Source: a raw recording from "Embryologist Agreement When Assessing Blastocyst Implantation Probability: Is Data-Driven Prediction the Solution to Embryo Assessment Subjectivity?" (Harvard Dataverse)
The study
Embryologists and a model graded videos of human IVF embryos for implantation probability, to examine how far assessments agree; three embryologists also gave morphology scores. Grades and outcomes for this embryo are not given. There are no treatment or control groups.

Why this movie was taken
It is one recording of the collection, not chosen for what it shows. One living human embryo lies in a round microwell of a time-lapse incubator (EmbryoScope-type, inferred). Grey is label-free transmitted light at one focal plane, so parts of the embryo may be out of focus; there is no fluorescent marker. The large ring is the well wall. 492 frames, about 15 min apart (slightly uneven), run from 0.4 h to 123.4 h on the instrument's clock; zero is inferred to be insemination. Frame 100 = 25.1 h, 200 = 50.2 h, 300 = 75.2 h, 400 = 100.4 h. No stimulus or treatment is recorded; insemination method and culture conditions are unknown. Pixel size is unknown. Corner labels are blanked; compressed video was shrunk, with fixed contrast and no registration. A later part without the embryo was cut. Abrupt whole-field changes of position, focus or brightness are probably instrument or dish handling.

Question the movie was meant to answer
How does this embryo's appearance change over the recording, and when does each visible change occur?

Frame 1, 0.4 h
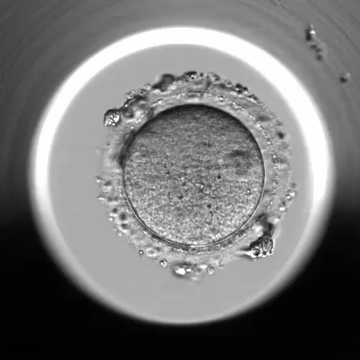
This is a single human egg at the very start of development, probably just inseminated, since the clock reads 0.4 h. One large, round, finely granular cell lies inside the zona pellucida, the glycoprotein coat that binds sperm and later holds the blastomeres together. Clumps of cells and debris cling to the zona's outer face, most likely remnants of the cumulus-corona cells that nourished the oocyte in the follicle. Because most of that layer is already gone so early, sperm injection is a plausible guess, but the method is not recorded.

In human eggs generally, sperm-triggered calcium oscillations release the metaphase II arrest; a second polar body is extruded within hours, two pronuclei form and later break down, and cleavage follows at about a day. Stored maternal RNA and protein drive these first divisions until the embryonic genome takes over, around the four- to eight-cell stage, before compaction and blastocyst formation. The recording tests how far, and when, this embryo follows that course.

For now the ooplasm shows no pronuclei and no cleavage furrow, and the cell nearly fills its zona, leaving little perivitelline space. No polar body is clear in this plane, so meiotic stage and fertilization remain unproven; the dusky patch near one side of the cytoplasm is unidentified.

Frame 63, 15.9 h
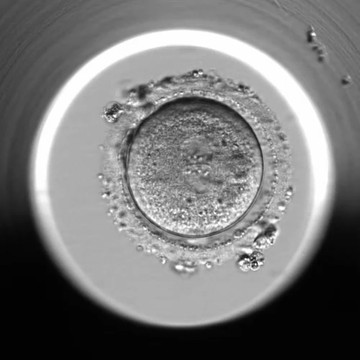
The egg has become a zygote: by 15.9 h two pronuclei lie pressed together at its centre, each lined with bright nucleolar precursor bodies along the shared boundary. A faint line at the future boundary shows by 9.7 h, and the pair becomes clearer between 13.4 and 15.9 h. Two pronuclei support normal fertilization, one set of chromosomes probably coming from each parent. In human zygotes, sperm-centrosome microtubules and dynein draw the pronuclei together, and chromatin gathers with the nucleolar precursors at their interface, ready for the first mitosis.

Meiosis probably finished much earlier. The dusky patch noted at the start sharpens into a rounded body by about 2 h, and a second body appears abruptly beside it between 2.9 and 3.2 h. Timing and position fit release of the second polar body beside the first, both seen out of focus above or below the egg; human IVF laboratories look for that extrusion by 6 h after insemination (PMC8967308). Cytoplasmic aggregates remain possible. The ooplasm has also grown coarser, with a clearer rim under part of the cortex, probably because organelles have moved inward around the pronuclei.

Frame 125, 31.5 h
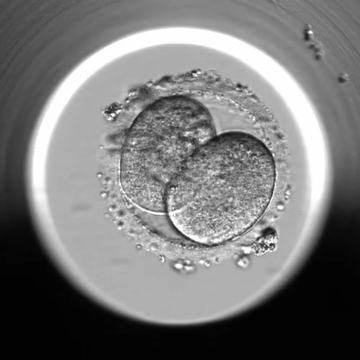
The zygote has completed its first mitosis and is now a two-cell embryo. The pronuclei and their nucleolar precursor bodies are last seen at 21.2 h and gone by 21.4 h; the cell stays round for two hours more, elongates at 23.4 h and is two separate blastomeres by 23.7 h. Pronuclear breakdown thus precedes cytokinesis by a little over two hours, time for the spindle to assemble and align the chromosomes, while the cut itself takes about 15 minutes. CDK1-cyclin B probably triggered the breakdown, and an actomyosin ring then divided the cell. The daughters look similar in size, as expected from a central spindle, and lie within the same zona; cleavage partitions stored cytoplasm without growth, opening perivitelline space beside the cleft.

The following 8 h is a slower phase with no further division, probably the second cell cycle of DNA replication and preparation for mitosis. The blastomeres initially overlap, then shift so that their boundary is clearer, through rolling or changing contact. Small vesicles lie in the cleft from about 25 to 29 h but are not visible at 31.5 h; they may be cytoplasmic fragments or polar-body material, resorbed or simply out of focus. No nucleus is clear in either cell.

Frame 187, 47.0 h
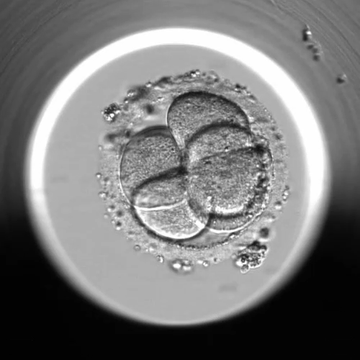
The embryo completes its second round of cleavage and begins its third, reaching five blastomeres by 46.0 h. The two cells divide about three hours apart: one elongates at 34.5 h and is two by 34.7 h, while its sister stays whole until 37.2 h, creases at 37.5 h and is split by 37.7 h. Each cell probably runs its own cell-cycle clock on maternal stores, and each furrow closes within about 15 to 30 minutes, fast beside an 11 to 14 h cycle.

The first pair of daughters does not settle at once. From 36.0 to 37.2 h they roll across each other with creased, lobed outlines, suggesting a cortex still contracting unevenly after cytokinesis; an extra, incomplete furrow cannot be excluded, but only four cells stand out by 39.2 h. These slide from a nearly flat arrangement into an overlapping one, so their contacts are still loose.

The third round opens when the large blastomere on one side, single and smooth at 45.7 h, becomes two overlapping cells by 46.0 h. Small vesicles near the cleft from 36.0 h, later lining the opposite edge, are probably cytoplasmic fragments shed around division. Boundaries stay distinct, so compaction has not begun.

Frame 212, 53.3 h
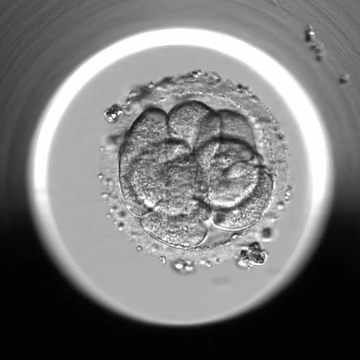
The embryo goes through its third round of cleavage, rising from five blastomeres to about seven by 53.3 h, with an eighth possible behind the others. Until 49.5 h the cells mainly slide over one another. The large blastomere opposite the left-hand pair then becomes creased and lobed from about 49.7 h and stays so for two hours, before a deep cleft separates a daughter beside the zona between 51.8 and 52.3 h. The upper blastomere behaves differently: it is smooth and whole at 53.0 h and two smaller cells by 53.3 h. Furrowing is thus fast compared with the wait between divisions, the cells remain out of step by several hours, and they differ in how much their cortex deforms beforehand. In human embryos generally, major genome activation begins around this stage, but these images cannot show it.

Clear vesicles beside the zona at 48.0–49.0 h later become inconspicuous, perhaps resorbed or out of focus. Cell outlines remain lobed, without compaction.

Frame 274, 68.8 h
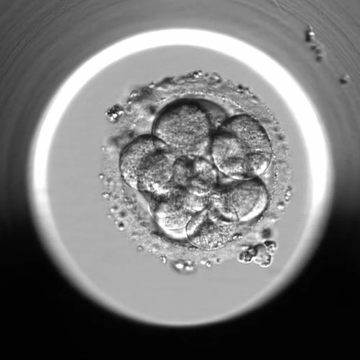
The embryo completes its third round, pauses at about eight cells, then begins its fourth. An eighth profile emerges between the two lowest blastomeres from 54.3 to 55.3 h, probably the last daughter of the third round. By 58.5 h the creased, lobed blastomeres have relaxed into smoother, rounder cells, as expected when cortical actomyosin settles after cytokinesis. Until about 65.5 h they mainly shift around one another, in a roughly ten-hour interphase-like pause. In human embryos generally, cells at this stage come to depend on new embryonic transcripts as maternal stores decline, which these images cannot test.

Division resumes when the broad lower-left blastomere, still whole at 65.8 h, is crossed by a deep crease at 66.0 h and replaced by separate smaller cells by 66.3 h, too quickly for simple rolling to be the likelier cause. From 67.3 h small rounded bodies also crowd the centre, either small daughters or cytoplasmic fragments; no nuclei are visible to decide. Nine or more cells are probably present, but overlap prevents a firm count.

Deep clefts and bulging outlines show that cortical tension still outweighs cell-cell adhesion: compaction, which in other studies needs E-cadherin contacts and actomyosin contractility, has not begun.

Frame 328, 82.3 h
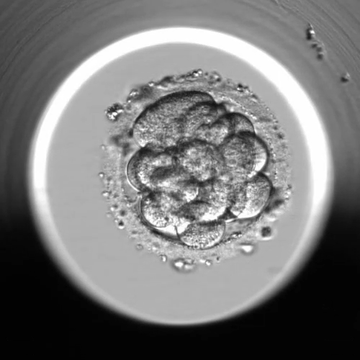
The embryo moves further into its fourth round of cleavage, still without compacting. Until 77.8 h it is mostly rearranging: rounded blastomeres slide past one another, and about nine or ten are discernible at 73.3 h. Clearer change comes late. By 78.6 h a small rounded cell stands out beside the upper right-hand blastomeres, and a lower-right blastomere that is single at 78.8 h is crossed by a boundary by 79.3 h, probably a division. By 82.3 h many smaller profiles crowd the centre, perhaps twelve or more cells, although rolling could expose some that were hidden.

The contacts have not clearly tightened. Cell boundaries in the middle of the embryo are as sharp at 82.3 h as at 80–82 h, and the outer edge is still scalloped, so each blastomere keeps its own rounded surface. The upper cell does form a broad, elongated cap against its neighbours, but overlap, or elongation before division, could produce that without stronger adhesion.

The small central bodies at 68.8 h give way to broader rounded cells by 73.3 h, making fragments a less likely explanation for most of them.

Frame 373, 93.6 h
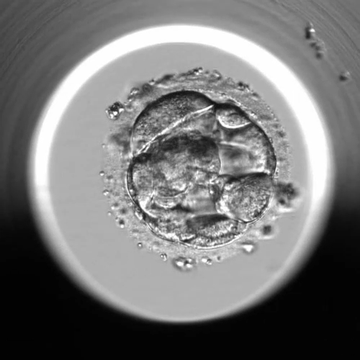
The embryo compacts, then begins to cavitate into an early blastocyst. From about 82.6 h most blastomeres flatten together until their boundaries blur; boundary contrast falls by about a quarter, to its lowest near 88.8 h, as expected when E-cadherin contacts spread and cortical actomyosin tightens the outer surface. Compaction is not complete. The large upper cell stays apart and rounds up by 88.1 h, late to join or excluded. A granular lower blastomere is squeezed into a crescent between the mass and the zona with its own outline, either an excluded cell or an early flattened wall cell.

Boundaries sharpen again by 89.1 h, when a first slit opens between central cells. Clear gaps show by about 90 h, widen by 91.6 h and form broad spaces by 93.6 h, still crossed by cell margins. In other mammalian embryos, tight junctions seal the outer epithelium, Na+/K+-ATPase drives ions inward and water follows, opening small lumens that merge; that probably explains this growth. The outer cells now stretch into a thin wall, presumably nascent trophectoderm, and press against the zona, erasing most perivitelline space. The dense cluster on the opposite side could include the future inner cell mass, but its identity is unproven.

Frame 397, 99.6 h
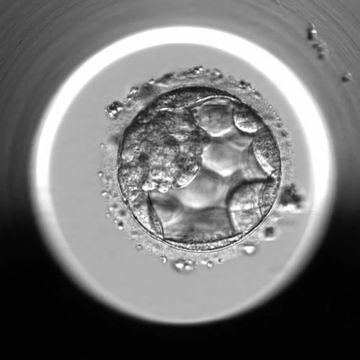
The embryo becomes a blastocyst with one broad cavity and a dense cell mass at one side. The lower space enlarges first, by 95.6 h, while the right-hand space shrinks and the upper cells bulge, leaving the outline strongly lobed at 96.6 h. This could be mitotic rounding, shifting contacts or a brief local leak. From 97.6 h the spaces widen and appear to join, and by 99.6 h the embryo is rounder, 7–10% wider, and pressed against a seemingly thinner zona. Continued fluid pumping behind sealed junctions would explain this, with pressure flattening the outer cells into trophectoderm. The polygonal outlines in the cavity are probably wall cells seen through the fluid.

The granular cluster is now the likelier inner cell mass, though it may include overlying trophectoderm. The large upper cell gives way to smaller lobes by 96.3–96.6 h, then a thin cap, suggesting division and incorporation rather than exclusion. Along the lower wall a granular strip remains sandwiched between the cavity's floor and the zona; whether it belongs to the epithelium or lies outside it cannot be told yet.

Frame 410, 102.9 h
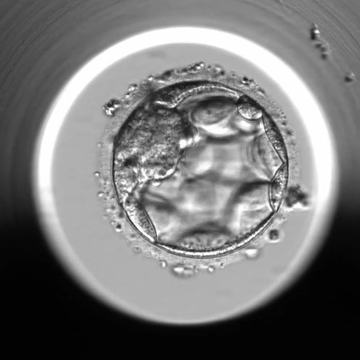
The blastocyst keeps expanding steadily, without collapse, as its cavity gains fluid and its wall stretches. Its diameter grows by about 7% in 3.3 h, roughly a fifth more volume if it is near-spherical, consistent with continued ion and water transport behind sealed junctions. Trophectoderm cells along the right flank flatten into spindle shapes tapering toward their junctions, while the polygonal outlines seen through the fluid broaden and blur, supporting their identity as wall cells under stretch.

The granular mass draws in and smooths, its individual outlines becoming harder to see from 101.1 h. Tighter adhesion among inner cells could explain this, strengthening the inner-cell-mass reading, although tilting or a focus change could contribute.

Some wall cells resist flattening. One near the upper right looks rounded at 100.6–101.1 h, then gives way to a smaller oval beside another profile by 101.9 h, possibly a division. Another bulges inward from the lower wall from 101.9 h, perhaps rounding for mitosis or moving into focus.

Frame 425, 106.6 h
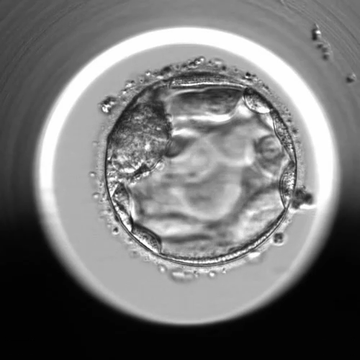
The blastocyst keeps inflating while its trophectoderm adds cells, so the wall grows by division as well as stretch. Diameter rises another 8–9%, over a quarter more volume if near-spherical, with no collapse; continued fluid transport behind sealed junctions would explain this. The upper wall thins from a thick crescent to a narrow strip.

The clearest division is in the flank below the inner cell mass: one long spindle-shaped cell darkens and thickens by 104.1–104.6 h, becomes two rounded, cleft-separated cells by 105.4 h, then both flatten again by 106.6 h. Both daughters stay in the wall, as expected when the spindle lies parallel to the epithelium. A right-flank cell looks rounded from 105.4 h, perhaps nearing mitosis, but is out of focus. The lower bulge seen earlier subsides by about 104.1 h without clear daughters.

The presumed inner cell mass draws into a smoother, more discrete oval, probably through tighter adhesion, though rotation could contribute. The dark body beside it from 105.4 h is unidentified.

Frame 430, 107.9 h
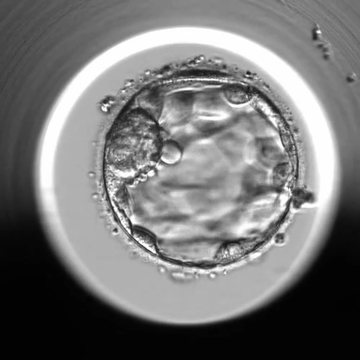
The presumed inner cell mass pulls itself into a tighter, rounder body while the blastocyst grows only slightly, about 2–3% in diameter, without collapse. Its upper edge draws away from the neighbouring wall by 107.4 h, and its outline sharpens, probably through stronger adhesion and cortical tension among its cells, though tilt or focus may help.

Two fast events come last. On the cavity-facing surface of the mass, a bright vesicle pair appears at 107.6 h where none was visible at 107.4 h, and by 107.9 h a smooth, clear sphere stands there. Its speed and lack of granules suggest a bleb, membrane pushed off the cortex by internal pressure, or a swelling fluid vesicle. A dying cell's bleb is possible, since apoptosis occurs in normal human blastocysts, but nothing here proves it.

In the lower wall, the granular strip that had lined the zona throughout is gone between 107.6 and 107.9 h, leaving only a thin wall, and a rounded body stands at its right-hand end. The strip probably contracted into that body. If it was a wall cell, pulling in could strain its junctions; if it was an excluded cell under the wall, it may merely have been released as local pressure shifted. The right-flank profiles rearrange too, so a shift of the embryo through the focal plane may contribute.

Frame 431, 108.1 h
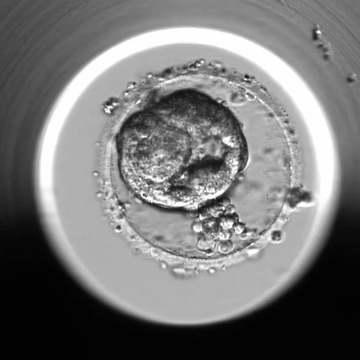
The blastocyst collapses within about 15 minutes: its cavity fluid escapes and the stretched trophectoderm recoils. Its diameter falls by about a third, implying 70–75% volume loss if near-spherical, beyond the 50% loss used to define human blastocyst collapse (PMC6993169), and only dark, slit-like remnants of cavity remain. A junction leak under pressure, with elastic and actomyosin tension driving the recoil, probably explains this speed; pump failure alone should deflate it more slowly. The cause of such spontaneous collapses is not established (PMC10546075). The wall cells thicken into a dark, granular rind around the inner cell mass, which stays rounded and similar in size. The zona also looks thicker and slightly smaller, as expected when stretch is released.

A vesicle-covered body is exposed between embryo and zona, close to where the lower-wall strip had rounded up one frame earlier, so it is probably the same material. That rounding came just before the leak, but order alone cannot make it the cause. In other human embryos, cells left out at compaction remain on the blastocyst's outer surface (PMC5575028). Small pale vesicles also lie beside the zona at the upper right, where an oval profile had been; that profile may have been excluded material rather than a dividing wall cell. The clear sphere is no longer identifiable; whether its appearance was linked to the leak is unknown.

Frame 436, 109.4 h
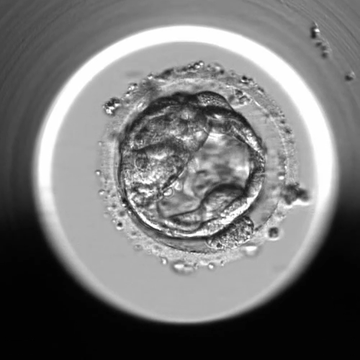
The blastocyst reseals and reinflates within about an hour, so the collapse was a reversible leak rather than loss of the epithelium. Its cavity opens from slits at 108.4 h into one broad space by 109.4 h, and its diameter recovers by about 16–19%, at least half again the collapsed volume if near-spherical. Steady growth suggests that junctions have closed and ion-driven water transport has resumed. The trophectoderm is still thick and bulging, especially along the lower wall and at a new outward dome on top, because pressure has not yet flattened it. The zona shrinks slightly further, probably by elastic recoil, leaving a gap on the right.

The presumed inner cell mass loses its round outline and lies along the wall with a straighter cavity-facing edge, though overlying trophectoderm may contribute.

Outside, the many vesicles give way by 108.9 h to one smooth-edged granular body, which swells by 109.1 h and looks crinkled by 109.4 h. The vesicles were therefore probably blebs on a single cell outside the epithelium, perhaps retracting or fusing; its viability is uncertain.

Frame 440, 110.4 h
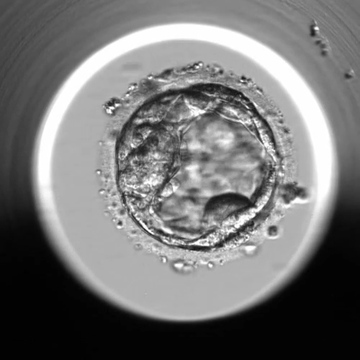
The blastocyst keeps refilling, and its trophectoderm is being pressed flat against the zona again. Diameter grows steadily by about 12% in an hour, roughly 40% more volume if near-spherical, so the reseal is holding and fluid transport is continuing. The gap on the right nearly closes, and the outward dome on top is flattened into the wall by 110.1–110.4 h. The excluded granular cell is squeezed from a plump body into a thin strip between wall and zona, showing how material can stay hidden until a collapse exposes it.

As the upper wall stretches, bright-edged, angular cell outlines and strands open between it and the inner cell mass from 109.9 h, probably contacts pulled taut. The presumed inner cell mass becomes a narrower body with a steeper cavity-facing edge, and clear vesicles remain at its lower margin.

One lower-wall cell resists flattening, keeping a smooth dome into the cavity throughout. Mitotic rounding is possible, but no daughters appear.

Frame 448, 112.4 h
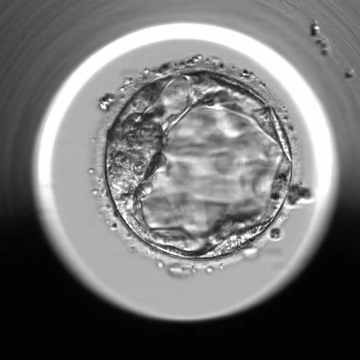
The blastocyst keeps reinflating without another leak, and its pressure now flattens the wall and thins the zona. Diameter rises by about 14% in 2 h, nearly half again the volume if near-spherical, consistent with sealed junctions and continued ion-driven water entry; it is still about 5% narrower than just before the collapse. The zona stretches visibly thinner, and the trophectoderm draws out into spindle-like profiles along the right flank.

The lower-wall dome changes last: it is still smooth, though lower, at 112.1 h and crumples into a dark, irregular profile by 112.4 h. With no clear daughters in three hours, mitosis is unlikely; flattening under pressure and a cell pulling away from its neighbours would both fit.

The presumed inner cell mass becomes narrower against the wall. Taut strands join its upper corner to the upper wall, and by 112.1 h a dark, angular cell points from its surface into the cavity. Residual adhesions under tension probably explain the strands; the faint line continuing from the point could be a cytoplasmic string, known between inner cell mass and mural trophectoderm in other human blastocysts (PMC9366165), or an out-of-focus wall edge.

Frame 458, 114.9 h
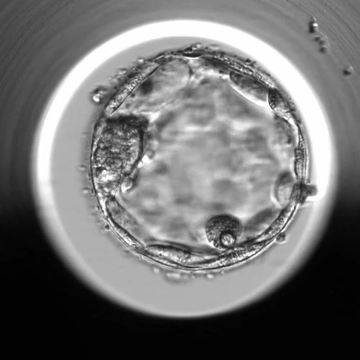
The blastocyst keeps expanding, passing its pre-collapse size, while one cell in its lower wall rounds up into the cavity. Diameter rises about 14–16% in 2.5 h, roughly half again the volume if near-spherical, and the zona thins further. With no leak visible, the junctions still hold.

The granular cell stands up as a dark, irregular mass with bright vesicles at its foot by 112.6 h, narrows at its base by 113.1 h and is nearly spherical by 113.6 h. Mitotic rounding is possible, but it remains single for two hours while its cytoplasm looks coarser and clear vesicles persist at its base. Inward extrusion of a stressed or dying cell, with neighbours sealing beneath it, is therefore likelier, though death is unproven. It arises exactly where the smooth dome had stood, so the dome was probably the same cell bulging inward before it contracted. On the outer side of the wall there lies the strip of excluded material, which may or may not be related.

The presumed inner cell mass becomes smaller in profile. Its dark, angular surface cell flattens into a crescent by 114.1 h; early hypoblast is only a guess. The strand to the upper wall thins and fades by 114.9 h, perhaps stretched, broken or out of focus.

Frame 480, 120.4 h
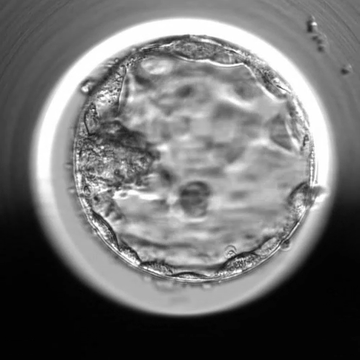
The blastocyst keeps expanding, more slowly, while the rounded cell from its lower wall comes loose inside the cavity and a neighbouring wall cell divides. The granular sphere is still on the wall at 115.4 h and free in the cavity by 115.6 h. It crosses the fluid, meets the presumed inner cell mass at 117.9 h and then stays at or beside its surface, sliding toward the lower margin, until about 120.1 h; by 120.4 h a gap has reopened. Free drift fits the first two hours, and weak adhesion or a tether the rest. With no daughters, mitosis is unlikely, supporting inward extrusion. The wall remains continuous where it left. Death is unproven.

In the lower wall, one cell thickens into a dome from 117.1 h, becomes two cleft-separated cells between 117.6 and 117.9 h, and both daughters spread back into the wall by 118.9 h. The trophectoderm thus replaces and adds cells while under stretch.

Diameter rises about 10% in 5.5 h, roughly a third more volume if near-spherical, so the junctions still hold. The zona is now very thin, but no breach is visible.

The presumed inner cell mass rounds into a smooth dome by 117.6 h, then becomes lobed and, by 120.4 h, a ragged wedge pointing into the cavity. Shifting adhesion among its cells could explain this, though rotation is equally possible.

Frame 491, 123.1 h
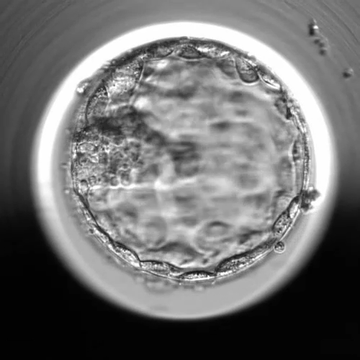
The blastocyst nearly stops gaining volume and roughly holds its size: its diameter stays within about 2% of the 120.4 h value, so fluid entry now about balances leakage and wall resistance. It seems largest near 122 h and perhaps 2% smaller by 122.9–123.1 h, when the lower wall looks more scalloped and a smooth cell domes inward at the upper right. A small pressure loss could cause both, as could mitotic rounding of that cell. Elsewhere, bulges in the upper and lower-left wall come and go within an hour or so without clear daughters. No collapse or zona breach is visible.

The loose granular sphere, apart at 120.4 h, is back at the tip of the presumed inner cell mass by 120.9 h and stays beside it, with a dark taper bridging the gap by 122.4 h and at 123.1 h. Renewed adhesion or a tether is plausible, though overlap in depth could mimic contact.

The mass itself changes from ragged to rounded and back to tapering, and from 122.4 h many small round profiles show in its lower part. They could be vesicles, fragments or small cells, perhaps exposed by a shift in focus; cell loss is unproven.

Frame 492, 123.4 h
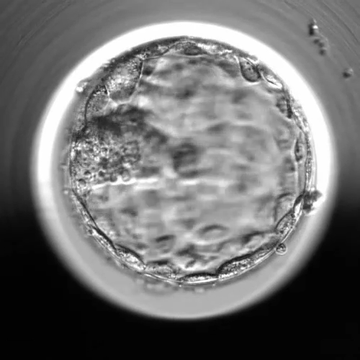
The blastocyst probably regains a little volume and ends the recording expanded, with its trophectoderm sealed and no hatching visible. Diameter rises about 1.5% in 15 minutes, roughly 4–5% more volume if near-spherical. That is close to the limit of what can be measured, but debris stuck to the zona shifts slightly outward while loose debris in the well stays put, so the growth may be real. The possible shrinkage at 122.9–123.1 h was therefore at most a brief, shallow pressure loss, with fluid entry again outpacing leakage. The lower wall flattens slightly, and the upper-right cell becomes a shallower, more angular dome without daughters, which favours slackening and re-stretching over mitosis.

A large granular cell beside the upper edge of the presumed inner cell mass now shows a rounder, sharper border into the cavity, through bulging or a small focus shift. The small profiles in the mass blur into finer granules, so cell loss remains unproven. The dark bridge to the loose sphere narrows or breaks, weakening the case for firm adhesion; overlap may have mimicked it.

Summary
The embryo divides a fixed stock of egg cytoplasm inside its zona, then joins the resulting cells into an epithelium that pumps fluid. A second body beside the first at 2.9–3.2 h is probably the second polar body, and two pronuclei, clearest from 13.4–15.9 h and gone by 21.4 h, support normal fertilization. Cleavage then gives two cells by 23.7 h, three by 34.7 h, four by about 38 h, five by 46.0 h, about seven by 53.3 h and eight by about 55 h, with sister cells dividing up to three hours apart. After a roughly ten-hour pause, cell number rises again from about 66 h. Blastomeres compact from about 82.6 to 88.8 h, a first slit opens at 89.1 h, and one broad cavity with an eccentric dense mass, the presumed inner cell mass, is present by 99.6 h. Sealed junctions and ion-driven water entry, known from other mammalian embryos, probably inflate it. At 108.1 h the blastocyst collapses within about 15 minutes, reopens its cavity by 109.4 h, and has outgrown its former size by 114.9 h. Wall cells divide at 105.1–105.4 h and 117.6–117.9 h. It ends at 123.4 h expanded, with flattened trophectoderm, a very thin zona and no visible hatching.

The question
The movie answers the question clearly for the main stages and partly for the details. One cell at 0.4 h becomes a multicellular, uncompacted embryo by 68.8 h and an expanding blastocyst by 106.6 h; the 110.4 h frame shows recovery from collapse, and 123.4 h shows full expansion. Pronuclear breakdown, the early cleavages, collapse and detachment of a wall cell can each be timed to about 15 minutes, and cavitation to about an hour. Counts beyond eight cells, the exact onset and completeness of compaction, lineage identity and cell death remain uncertain, because cells overlap in one unlabelled plane. Hatching cannot be wholly excluded where the embryo meets the well wall. Implantation potential cannot be judged.

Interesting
First, the blastocyst lost about 70–75% of its estimated volume at 108.1 h, then recovered. The collapse is certain and a brief junction leak is likely. In the preceding frame a granular strip along the lower wall had drawn into a rounded body and a clear bleb-like sphere had appeared on the inner cell mass; either could be linked to the leak, but one frame of timing is weak evidence. Faster, multi-plane imaging with a fluid tracer in donated embryos could locate a leak, and ouabain could test whether refilling needs Na+/K+-ATPase.

Second, a lower-wall cell rounded from 112.6 h and came loose into the cavity between 115.4 and 115.6 h, while the wall stayed continuous; it then spent about two hours at the surface of the inner cell mass. I am moderately confident of inward extrusion, which could remove stressed or abnormal cells without breaking the seal. Live nuclear and caspase reporters, then single-cell karyotyping, would test this.

Third, collapse exposed a granular body outside the epithelium, which was squeezed into a thin strip again by 110.4 h. It was probably the strip already seen along the lower wall since about 90 h, and perhaps the lower blastomere left outside at compaction. In other human embryos such excluded cells failed to join at compaction and often carried incomplete genomes after abnormal mitoses (PMC5575028). Its position is fairly secure, its history tentative; recovering it for DNA and viability analysis could show whether exclusion removed an aneuploid cell.

